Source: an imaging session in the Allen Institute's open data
# A slow beat and a two-step burst: motor cortex between waiting and acting

In this mouse, the upper layer of motor cortex seldom went quiet while the animal waited. It pulsed, about once every 1.4 seconds. One neuron fired large bursts in time with the pulse, often on several beats in a row, and stopped almost completely whenever the mouse drank.

The mouse was earning that water with a different neuron, whose activity drove a motorised spout. That neuron fired as part of another pattern. One group of cells climbed for about a second, then levelled off just as the spout-driving neuron and three partners burst together. Those partnerships existed before the day's first trial. The mouse seems to have succeeded mainly by calling up an existing pattern at the right moment. In nine of the 13 trials it missed, the slow beat carried on. In the other four, the beat vanished and the whole sampled field lay flat.

## The circuit and the task

Layer 2/3 of primary motor cortex is a network of interconnected excitatory and inhibitory cells. It receives sensory and thalamic input and feeds the layer 5 cells that carry commands out of the cortex. A brain-computer interface gives one of its cells a known job: the experimenter chooses a "conditioned neuron" and makes reward depend on that cell alone. In published work on this task, mice raised the conditioned neuron's activity within minutes, and more than that of most of its neighbours (Daie and colleagues, 2026 preprint, PMC12991118).

This session followed 21 hand-picked cells, 125 µm deep, in a female mouse of five and a half months. Her excitatory neurons made the calcium indicator GCaMP6s, which brightens after spikes and fades slowly. Activity is given as a percentage of each cell's baseline brightness. Each signal also includes light from the surrounding mesh of axons and dendrites, the neuropil.

A trial began with the water port pulling away and a sound. Whenever the conditioned neuron's signal exceeded a fixed threshold, the port stepped closer, with a lag of about 0.15 s. The mouse had 10 s to bring it within reach. The next trial waited until the neuron was quiet again. After a six-trial false start with the same neuron, in which she already won four, the mouse won 89 of 102 trials in 23 minutes.

The same cells were recorded for 3.6 minutes of rest beforehand and about 14 minutes afterwards, in two periods separated by a block of blue-light stimulation that is left out here. Light flashes belonging to that protocol appear to have been given during the task and the later rest. The mouse sat in a tube, so there was no running. Licks and brain motion are the only measures of her movement used here, and her earlier training is unknown.

## The waiting circuit

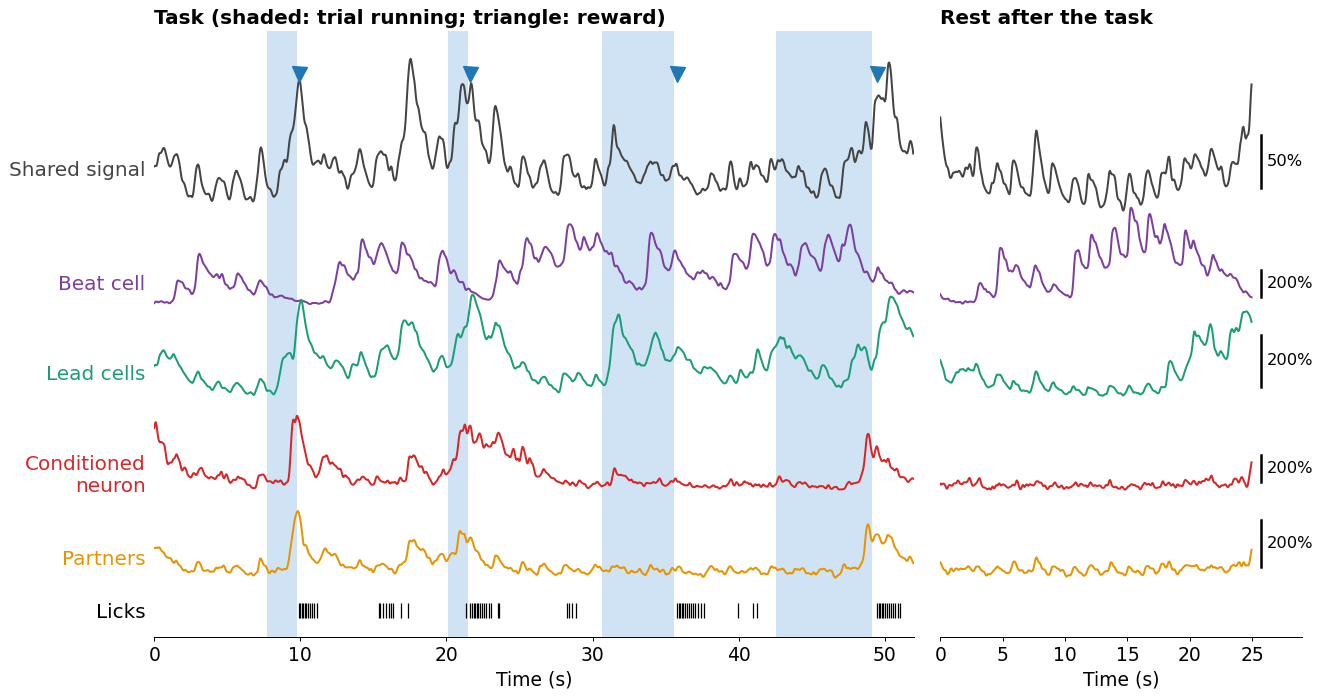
The traces show four consecutive trials and a stretch of rest. The "shared signal" is the median of 19 cells, leaving out the conditioned neuron and the rhythmic cell, which I call the beat cell. The lead cells and partners, described below, are shown as group averages. In the first two trials the conditioned neuron bursts promptly and the beat cell fades. In the last two the conditioned neuron is weak or late, and the beat cell keeps going.

**A slow wave runs through the whole sampled field.** During rest after the task, the shared signal oscillated at 0.65 to 0.70 cycles per second. Each wave measured about 25% of baseline brightness and rose faster than it fell, as calcium signals do. All 21 signals carried it, including those of cells that hardly ever fired. Much of it therefore probably comes from the neuropil, and reflects many nearby axons and dendrites becoming active together.

The wave came and went during the task, and was present between the light flashes. Waves of about the same size were already there before the task. They were less regular, but held the same pace for one stretch of about 45 s, so neither the task nor the flashes created the rhythm. The later regularity could reflect drowsiness or satiety.

The wave does not look like a fault of the microscope. During the later rest it was barely related to brain motion (correlations of 0.11 or less), though motion was sampled only about once a second, and it did not keep time with the instrument's position corrections. The strongest evidence that it is neural is that a cell fires to it.

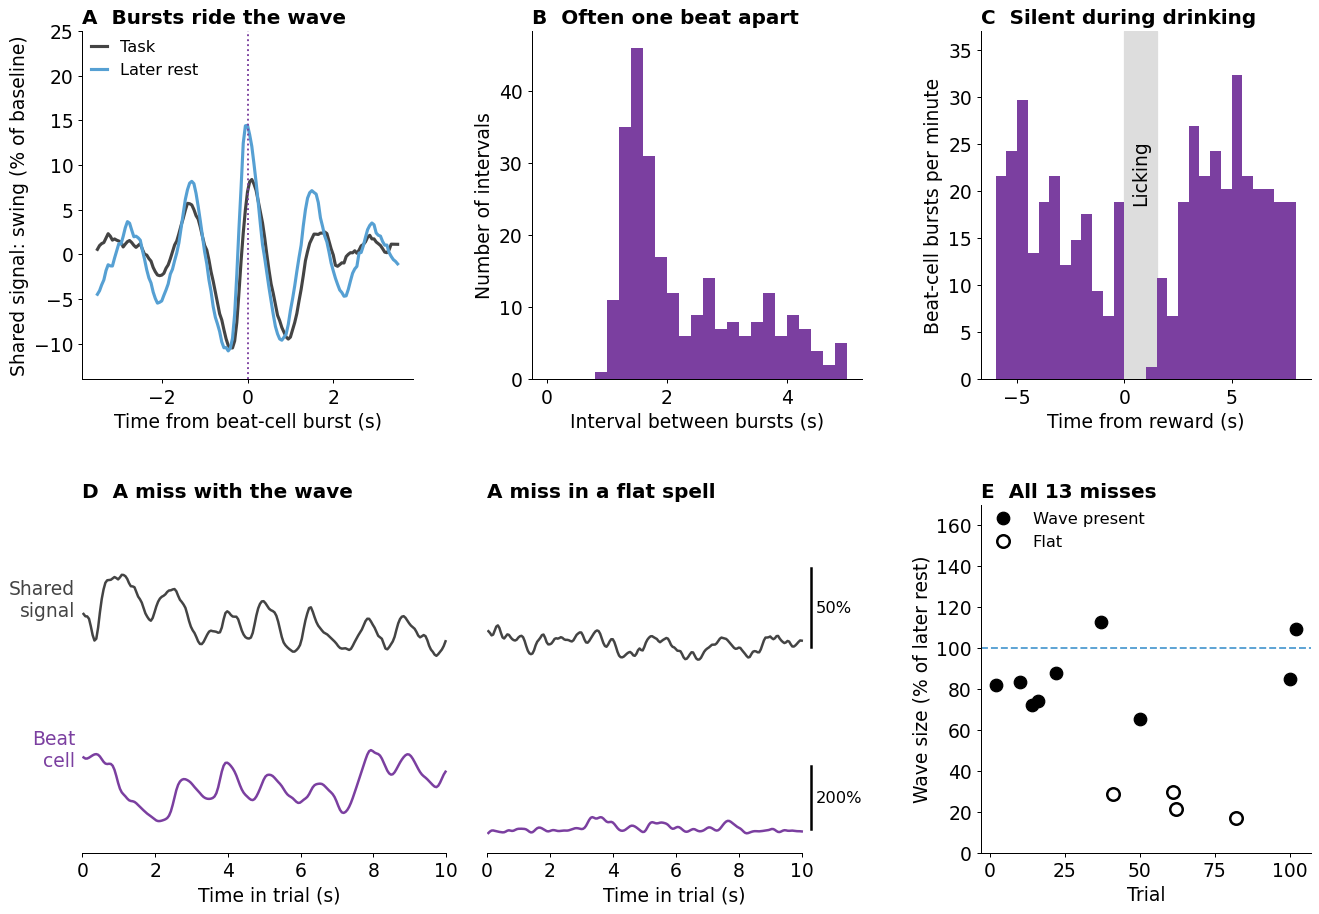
**One cell bursts on the wave and falls silent during licking.** The beat cell produced 334 bursts during the task, each typically adding 200% to its brightness. Seventy percent fell within one quarter of the wave's cycle, as the shared signal neared its crest; chance would put 25% there. The figure was about 80% before the task, and 86% and 90% in the two later rest periods. The shared signal had also crested about 1.3 s before each burst, on average (panel A), so the cell was joining a rhythm already under way. The wave continued during rest when this cell was silent, so the cell is a follower and not the source.

Nearly half of its intervals lay between one and two seconds, centred on 1.45 s, and hardly any were shorter (panel B). Between trials it burst 23 times a minute. That fell to 9 a minute during the port's final approach. In the first 1.5 s of drinking, summed over all 89 rewards, it burst once, where its average rate predicts 32 bursts (panel C). Water was not needed: in 54 unrewarded bouts of licking it burst twice, against 10 expected. It resumed a median of 3.7 s after reward, about two seconds after the main bout of licking ended.

Other work suggests a mechanism. In resting mice, motor cortex neurons receive large, slow swings of input, and movement flattens those swings. Layer 5 cells that rely on the peaks to reach threshold then fire less, while others gain steady excitation and fire more (Schiemann and colleagues, 2015, PMC4451462). The beat cell may be an upper-layer example of the first kind. Direct inhibition during licking would fit as well.

**When a trial stalls, the wave usually persists, but sometimes the field goes flat.** Taken over the 13 missed trials, the shared signal kept repeating itself: its correlation with its own value 1.45 s later was +0.17. During the long waits of slow successful trials it was +0.25. Around the port's arrival it was −0.26, but swings at the wave's pace were no smaller there, so the broad rise in activity may have hidden the beat rather than stopped it.

The misses were of two kinds (panels D and E). In nine, the wave kept 65 to 113% of its size in the later rest. In the other four it shrank to between 17 and 30%, and the cells sat close to baseline. These four fell within three flat spells of about 30 s each, and a similar spell lasted 48 s in the later rest. The cells kept their baseline brightness, so the microscope had not simply lost them. Since movement flattens slow swings, the mouse may have been busy with something else, such as grooming, but that is a guess. Losing the wave was evidently not enough to make the conditioned neuron fire.

It would be too simple to read the beat cell as a gauge of inattention. It burst only once in the four flat misses, and 13 times a minute in the other nine, well below its rate between trials. Higher activity just before a trial went, weakly, with a faster trial (rank correlation with trial time −0.22), partly because of the flat spells.

The wave also leaked into the interface. When the conditioned neuron was not bursting, its signal still crossed threshold 19% of the time at wave crests, against 7% in troughs. Measurement noise probably mattered more, since even on flat misses the port took four to six of the nine steps it needed, against four to eight on the other misses. Eleven of the 89 rewards came without a full burst, most with the help of smaller rises in the neuron, as in the third trial of the first figure. A device meant to listen to one cell was partly listening to noise and to the tissue around it.

## The acting circuit

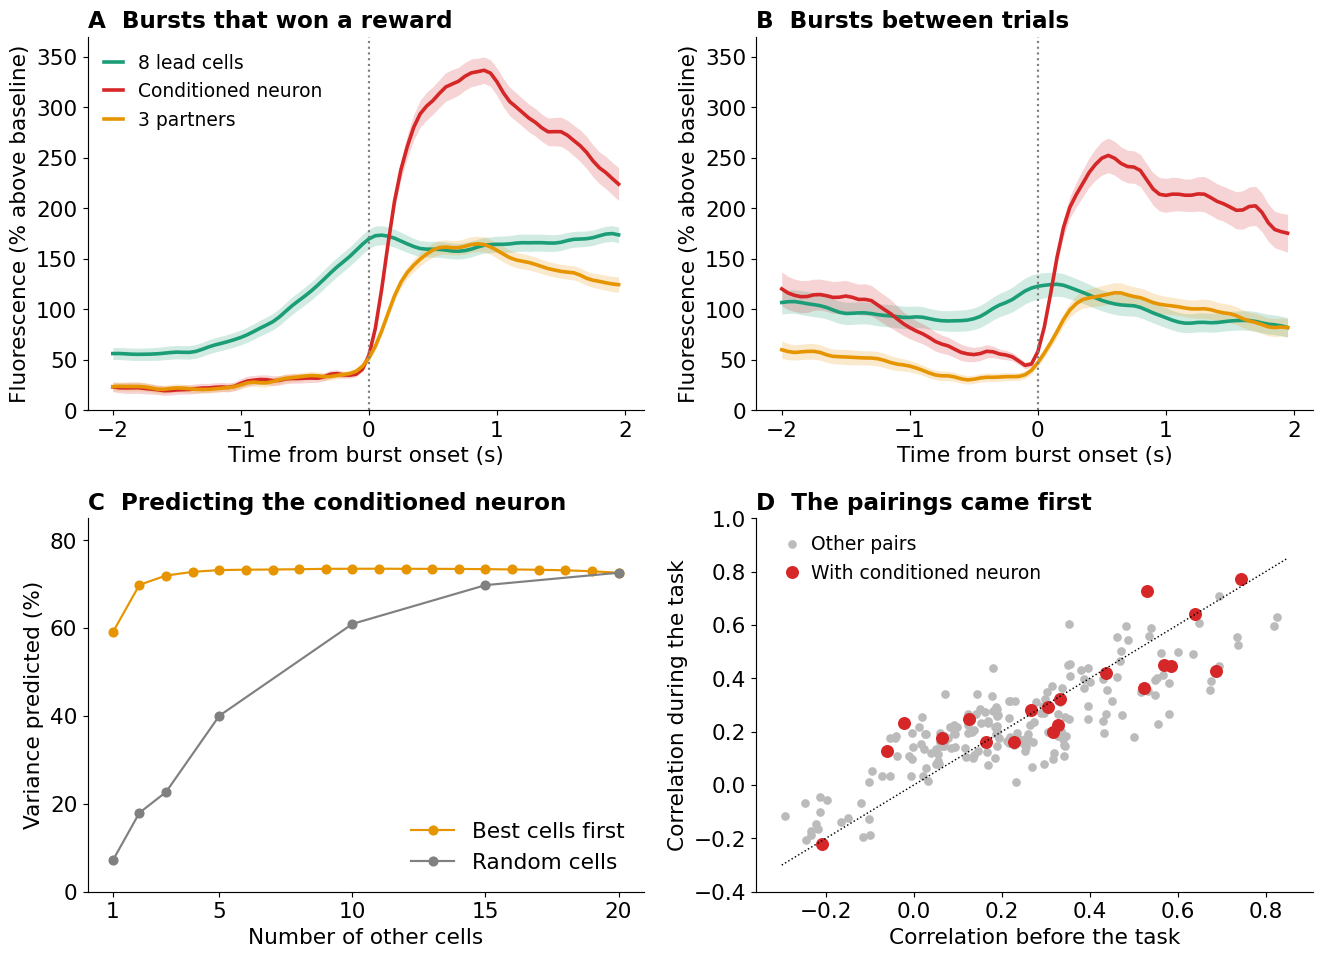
**The conditioned neuron fires with a small group that it already belonged to.** The other 78 rewards followed a burst in which the neuron rose to more than 150% above baseline, and typically 300 to 400%. The port arrived a median of 1.2 s after the burst began. Trials were fast or slow almost entirely according to when the burst started.

These bursts were not private. Eighteen of the other 20 cells brightened with them, one did not change, and the beat cell dimmed. Some of that is common background, but nine cells still rose after the shared signal was subtracted. Three were especially close partners. They rose within 0.05 s of the conditioned neuron (panel A) and correlated with it at 0.64 to 0.77.

Very few cells were needed to read out the signal that drove the port (panel C). On held-out stretches of the session, the best partner predicted 59% of the conditioned neuron's variance. The three partners predicted 72%, and all 20 cells 73%. A typical single cell gave 7%, and ten random cells 61%. The two quietest cells together gave only 3%, so a general glow cannot explain the match. Nor do the partners look like duplicate measurements of one cell: their frame-to-frame noise was nearly independent, and their size relative to the conditioned neuron varied several-fold between bursts. Some stray light between neighbours remains possible.

The group predated the day's conditioning (panel D). Across all 210 pairs of cells, correlations at rest beforehand matched those in the task at 0.84. The later rest periods matched at 0.81 and 0.85. The weights that predicted the conditioned neuron during the task also tracked it in the earlier rest, with a correlation of 0.84. Common input or strong mutual connections probably bind these cells, so that rewarding one rewards the whole group.

**Eight cells climb first, then level off as the burst begins.** These lead cells reached half of their rise 0.5 to 0.8 s before the conditioned neuron did. Four of them were strong, while the other four added little to the shared signal. The order of cells was similar in alternate trials (rank correlation 0.77). It was not just a quicker reaction to the starting sound, since the lead was still about 0.6 s in the 24 bursts that came more than 3 s into a trial.

The unexpected part is how the climb ended. The lead cells were gaining 110% of baseline per second just before the burst, and losing 26% per second just after its onset. They stayed bright, so they had probably slowed their firing rather than stopped. The same turn, after a shorter climb about a third as high, appeared in 52 bursts between trials, when the neuron had no control of the port (panel B). So neither the moving port nor the reward is needed to produce it. A weaker advance rise also preceded bursts at rest. Four lead cells rose again when the port arrived, while the conditioned neuron was already fading.

The first step did not guarantee the second. Of 138 sharp rises in the lead cells, half were followed by a burst within 2 s, against 26% of comparable random moments.

One possible mechanism is that the lead cells build up excitation until the partner group ignites, and that group then recruits inhibition which checks them. Another is that the two groups accompany successive parts of a body movement. There is a hint of such a movement: the brain shifted about 0.6 µm during rewarded bursts. Image displacement is unlikely to have created the bursts, since it accounted for only 15% of the conditioned neuron's variance, and bursts between trials came with no reliable shift. But about 60% of those between-trial bursts began within a second of a lick, against about 40% by chance. The mouse may well have been controlling the neuron by moving.

## From trial to trial

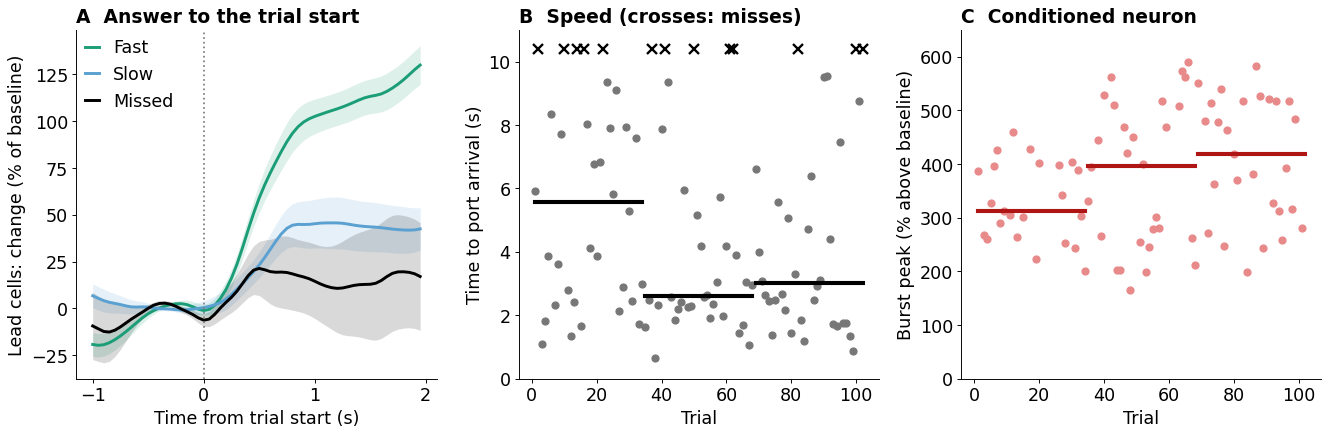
**The circuit's first answer to a trial forecasts how the trial will go.** Most of the 21 cells brightened in the first 0.8 s of a trial, and the beat cell dimmed. The lead cells began to rise within about 0.3 s of the port pulling away. They gained 52% of baseline on the 48 trials completed within 3 s, and 23% on the 41 slower successes. On misses they gained 16% (panel A). That low figure came from the four flat misses; in the other nine they responded, on average, as in slow successes.

This was more than an early glimpse of the burst itself. In 70 trials where the conditioned neuron had not yet begun to fire, a larger lead response still went with a shorter trial (rank correlation −0.41, allowing for time in the session). The lead cells' level before the trial predicted nothing. However, the shared signal's response forecast the outcome about as well. The deciding factor may be a broad arousal or movement response to the trial's start, in which the lead cells are simply prominent. Thalamic and noradrenergic inputs, both known to shape motor cortex activity during movement, are candidates.

**The conditioned neuron was well timed, but improved only modestly.** It burst 4.2 times a minute before the task, 6.0 during it, and about 2 afterwards. Timing added to that small increase. In a simple simulation of the port, its recorded activity won within 3 s on 45% of real trial starts. Starting from random quiet moments in the task gave 22%, and starting in the earlier rest gave 12%.

Across the three thirds of the session the mouse won 29, 29 and 31 of 34 trials. The median trial, counting misses as 10 s, shortened from 5.6 s to 2.6 s and then 3.0 s (bars in panel B), and slow drift in baseline brightness did not account for this. Rewarded bursts grew from about 310% in the first third to 400% afterwards (panel C), while the partners' responses did not grow. But the gain was not confined to the conditioned neuron: in the second before the port arrived, three lead cells gained more over the session than it did.

The evidence for learning is thin. The changes in trial time and burst size were statistically borderline (p of 0.05 and 0.04), and trial time showed no reliable steady trend. The neuron's spontaneous bursts before the task already reached about 410%. The lead cells' response to the trial's start did not reliably grow. The flash schedule changed and the image shifted by a few micrometres late in the first third, so other causes cannot be excluded.

## What this suggests about the circuit

In this one session, a patch of motor cortex showed two main patterns within seconds of each other. In one, slow shared waves paced a cell that was nearly silent during licking. In the other, lead cells climbed and a small, stable group burst. Occasional flat spells had little of either. My interpretation is that the mouse's main problem on each trial was to start the second pattern; whether that requires stopping the wave is unknown. The published study proposes that learning reroutes preparatory activity, present before a trial starts, towards later-firing cells that control the conditioned neuron. The lead cells would be candidates for the receiving end of that route, but their order of firing does not establish a connection.

The wave's origin remains open. It resembles the slow synchronised activity of quiet or drowsy cortex. However, some mouse lines engineered to make this family of indicators show abnormal, epilepsy-like cortical events, typically 0.1 to 0.5 times per second. These occur mostly in a different genetic cross and occasionally in close relatives of this one (Steinmetz and colleagues, 2017, PMC5604087). The wave here was somewhat faster, but without an electrical recording an abnormal rhythm cannot be ruled out. And because the 21 cells were chosen by hand, probably for being active, their proportions should not be taken as those of the whole layer.

